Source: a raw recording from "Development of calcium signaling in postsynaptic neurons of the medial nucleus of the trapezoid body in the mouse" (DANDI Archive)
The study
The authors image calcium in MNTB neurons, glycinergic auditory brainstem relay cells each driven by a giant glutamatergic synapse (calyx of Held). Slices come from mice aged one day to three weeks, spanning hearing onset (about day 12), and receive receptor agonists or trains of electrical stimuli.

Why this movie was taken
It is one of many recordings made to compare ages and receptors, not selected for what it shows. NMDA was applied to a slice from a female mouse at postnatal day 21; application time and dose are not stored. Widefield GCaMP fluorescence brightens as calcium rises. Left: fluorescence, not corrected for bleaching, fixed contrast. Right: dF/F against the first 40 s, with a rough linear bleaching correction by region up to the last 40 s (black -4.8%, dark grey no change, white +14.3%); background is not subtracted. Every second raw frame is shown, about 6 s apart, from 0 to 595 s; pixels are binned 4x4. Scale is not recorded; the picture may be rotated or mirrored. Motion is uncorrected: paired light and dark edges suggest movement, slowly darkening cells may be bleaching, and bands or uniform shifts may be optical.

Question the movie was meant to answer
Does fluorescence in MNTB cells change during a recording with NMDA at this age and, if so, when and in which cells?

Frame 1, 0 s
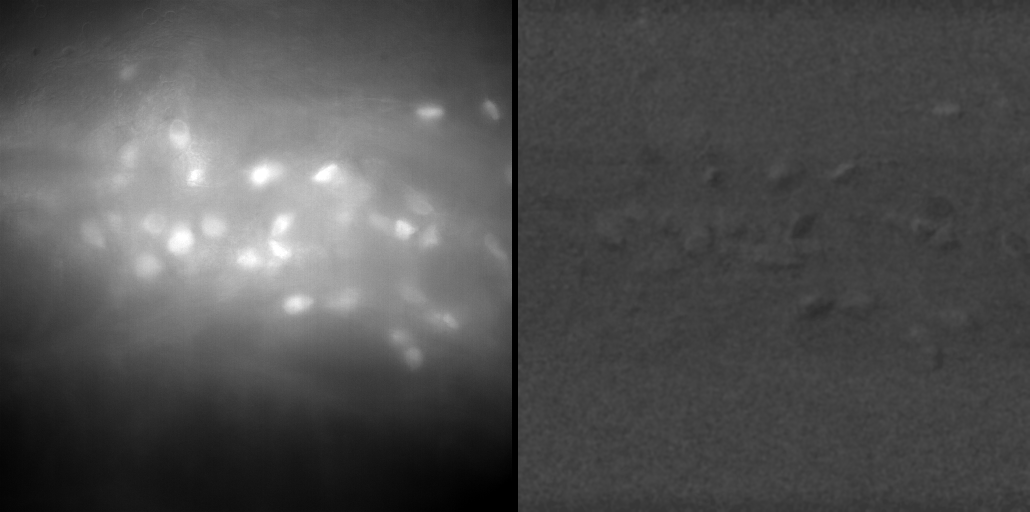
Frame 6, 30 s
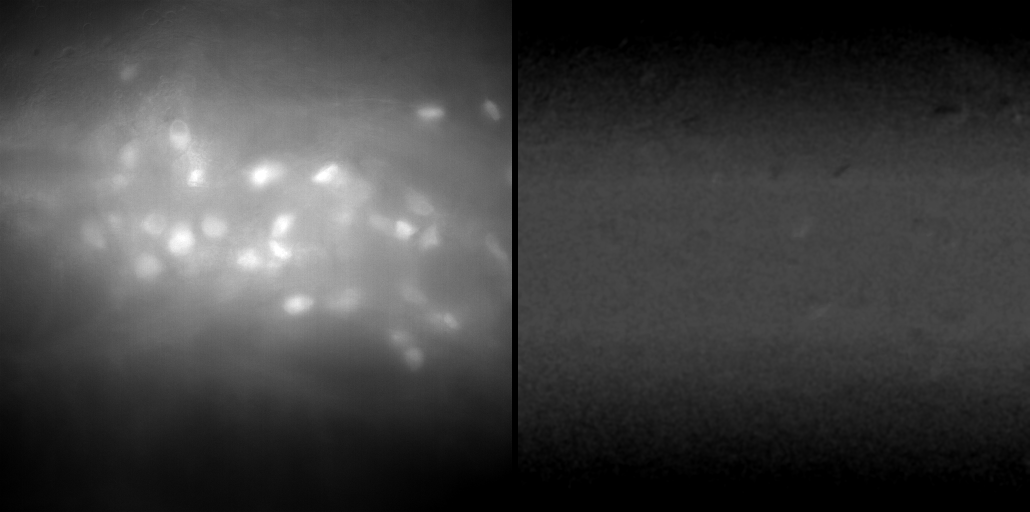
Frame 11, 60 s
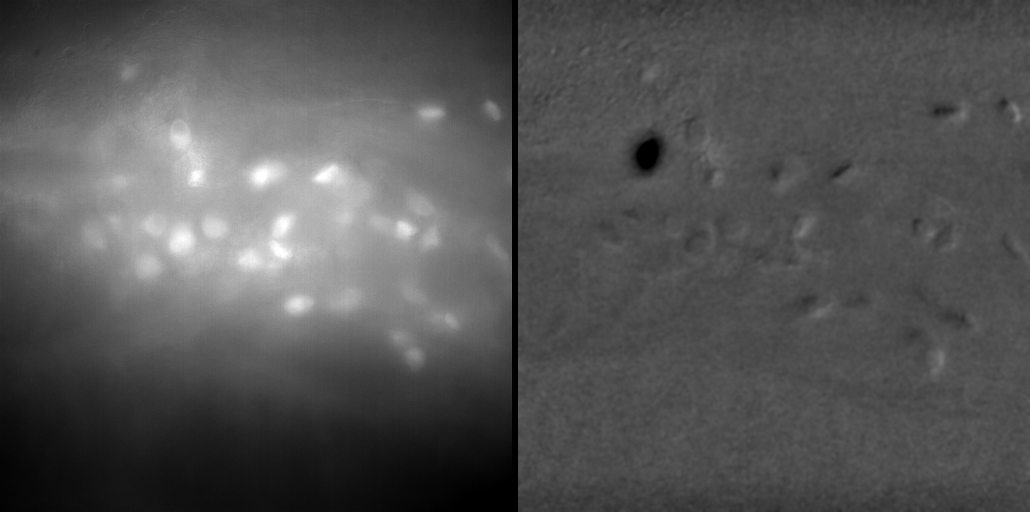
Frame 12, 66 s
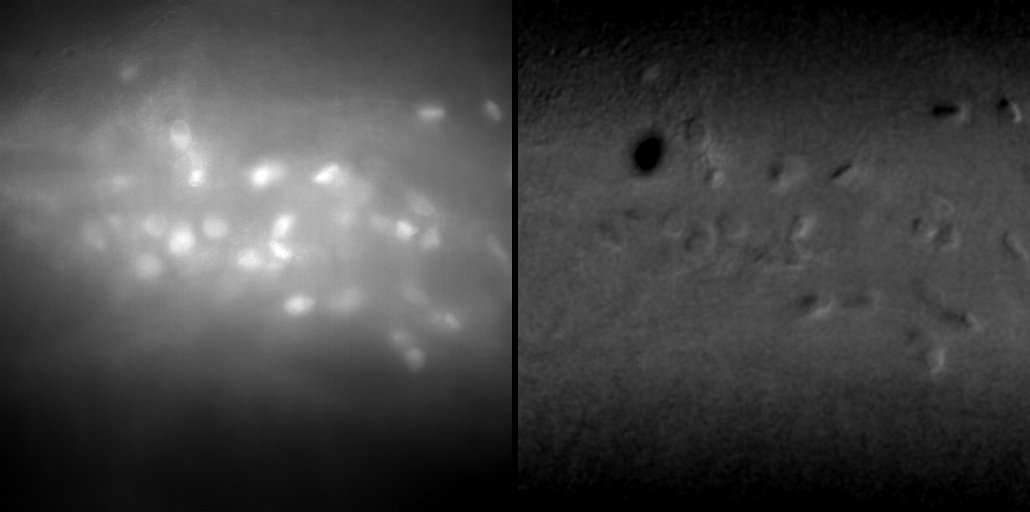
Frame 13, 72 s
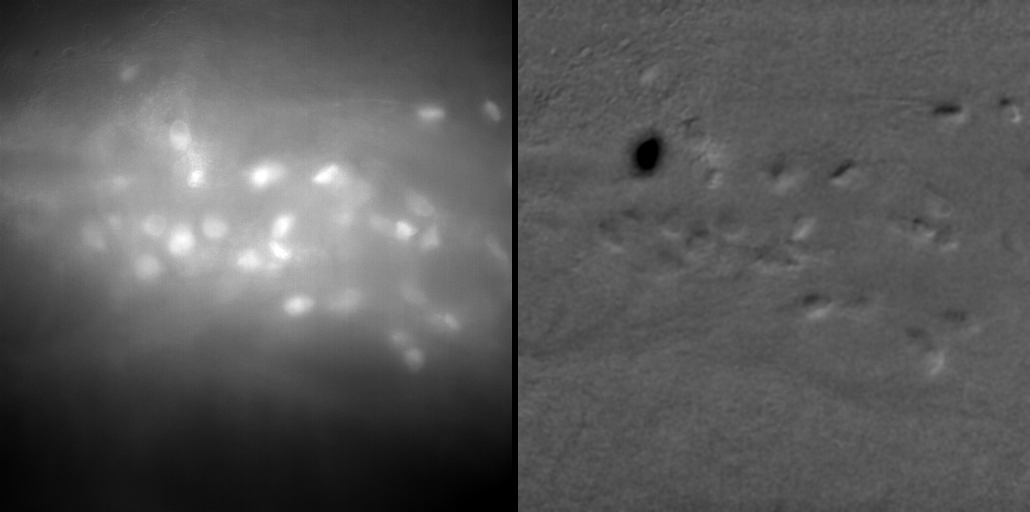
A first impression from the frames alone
One neuron empties its GCaMP within about 12 s, leaving a faint halo that spreads outward. Seen: the soma brightens very slightly at 36 s, loses most of its signal above its surroundings by 48 s and never returns, while a faint light halo appears around it at 42 s and widens by 48-54 s. Neighbours keep their signal. Inference: the membrane failed and cytosolic indicator escaped. A calcium fall, bleaching or refocusing should not leave an expanding halo. This may be a single-cell lysis event caught in time, and it may precede any drug action because it comes so early.

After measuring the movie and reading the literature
A neuron bursts, spilling its glowing calcium sensor
In a brainstem slice, one nerve cell of about 25 visible lost its fluorescent calcium sensor within seconds while a glowing cloud spread outward about as fast as an escaped protein should, which suggests that its membrane broke during imaging.

Tests that would prove membrane rupture could not be run: there is no dead-cell dye, no tdTomato channel, no vehicle slice and no unbinned full-rate data. What follows is a strong indirect case for 1 of about 25 somata.

That neuron is steady for 30 s, brightens slightly at 36 s, loses half of its contrast by 42 s and all of it by 48 s, then stays about 5% darker than the surrounding haze for nine minutes. Its light appears around it. At 48 s the ring at 28-42 px gains 39 raw units, against an SD of 3 and a maximum of 10 at 243 random sites, on all four sides. The squared width grows roughly linearly and extrapolates to a release at 40-42 s; none of 60 random sites shows a growing halo. Halo light is 0.9 to 1.4 times the light lost, depending on background offset; a fit-free count is 1.72 at 42 s, 0.93 at 48 s, then falls as light leaves the ring. With an assumed 0.65 um pixel, from the 40x objective and Zyla camera in Methods, spread is 25-36 um2/s, near what I expect for a GFP-sized protein in brain tissue.

Could processing have made it? Bleach correction, dF/F and display scaling act only on the right panel; I used the left. Binning and 8-bit storage can coarsen but not create an outward-moving ring. Horizontal light bands do contaminate single frames, and row referencing removes them. Widefield imaging sums depth, so light from above and below is included: a cell leaving focus would also spread light, but the field stays sharp and the void compact. Skipped frames limit timing to 6 s.

Against a simple story: two further somata vanish permanently, near 180 s and 415 s, which the reader missed. One has a weak, brief halo and the other none that can be separated, so halo and loss need not go together. One bright soma 70 px away rises in the same frames, though it began earlier; the nearest soma does not. A calcium rise around the dying cell may add to the halo.

No comparable loss appears in five other movies, but only 118 of their 202 somata could have shown one, and one movie was blind. An unhealthy slice is my guess; the cause is untested, and drug timing is not stored.

The source text I read does not mention it. The nearest paper opened, PMC11232372, images dying GCaMP-filled neurons in slices; calcium entry before rupture is known in other cells. This is a clear example of a known kind of event.

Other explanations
1. Calcium fall or bleaching in an intact cell (about 0.02): no expanding halo expected, and the soma falls below its surroundings while neighbours change slowly. For the third lost cell, which has no separable halo, this rival is not excluded by the halo test; only the abrupt, permanent step speaks against it.
2. The cell leaves focus and blurs (about 0.03): would also widen light. Against it: stable field sharpness, compact soma-shaped void (23 px against 19 px), darkness below the haze, and a blur near 90 px radius would need tens of micrometres of movement by one cell.
3. Calcium rise in surrounding GCaMP-positive processes triggered by the dying cell, as the main source of halo light (about 0.10): for, a bright soma at 70 px gains 15 to 46 over the rest of its ring in frames 7-13, and the balance exceeds 1 at frame 8. Against, the nearest soma at 29 px shows +7 to -8 (frames 8-11), the bright one began rising at frames 5-6 before the loss and lies in drifting texture, and the halo is a smooth isotropic Gaussian with protein-like speed. It would still follow a cell death, since the soma is lost.
4. Processing or display: see full report; excluded for the loss and, as far as binned data allow, for the halo.
5. NMDA-triggered lysis: compatible, neither shown nor excluded.

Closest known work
Nearest opened: PMC11232372 (abstract and passages). GCaMP6s with propidium iodide in acute neonatal cortical slices; GCaMP-filled, unresponsive neurons and dead cells are common near the cut surface and increase with incubation. Same: neurons dying in acute slices under GCaMP imaging. Differs: the passages read do not describe the moment of indicator escape or a spreading halo.
PMC10987646 (opened, passages): calcium influx precedes loss of membrane integrity and NINJ1-dependent release of cytosolic proteins. Same: order of events. Differs: macrophages and fibroblasts in ferroptosis.
PMC5299514 (opened, passages): small-molecule diffusion in slice interstitial space. Differs: no protein, no lysis.
PMC10410222 (not opened, abstract): tortuosity 1.6. PMC9313431 (not opened, abstract): delayed calcium deregulation in glutamate-treated cultured neurons.
Left as new: only the time-resolved protein cloud from 1 lysing MNTB neuron in slice.

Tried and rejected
- Polynomial background left horizontal bands and inflated halo light; replaced by row reference.
- Frame labels printed with the halo fit in a check are one too low; repeated correctly in a check.
- Halo at the second loss: ring gain 60%, 21%, 11% of core loss over three frames, below zero after; third: 24%, 18%, then below zero, overlapping bands and the first void.
- Bystander response: none in the nearest soma; one distant soma rises, starting before the event.
- Similar losses in 5 other movies: none, with the detector missing 84 of 202 implanted losses, including all 17 in rec_16244119.
- Growing-halo fit at 60 random sites: 0.
- Ten literature searches found no paper showing a GCaMP plume from a lysing neuron; openly licensed titles and abstracts only.

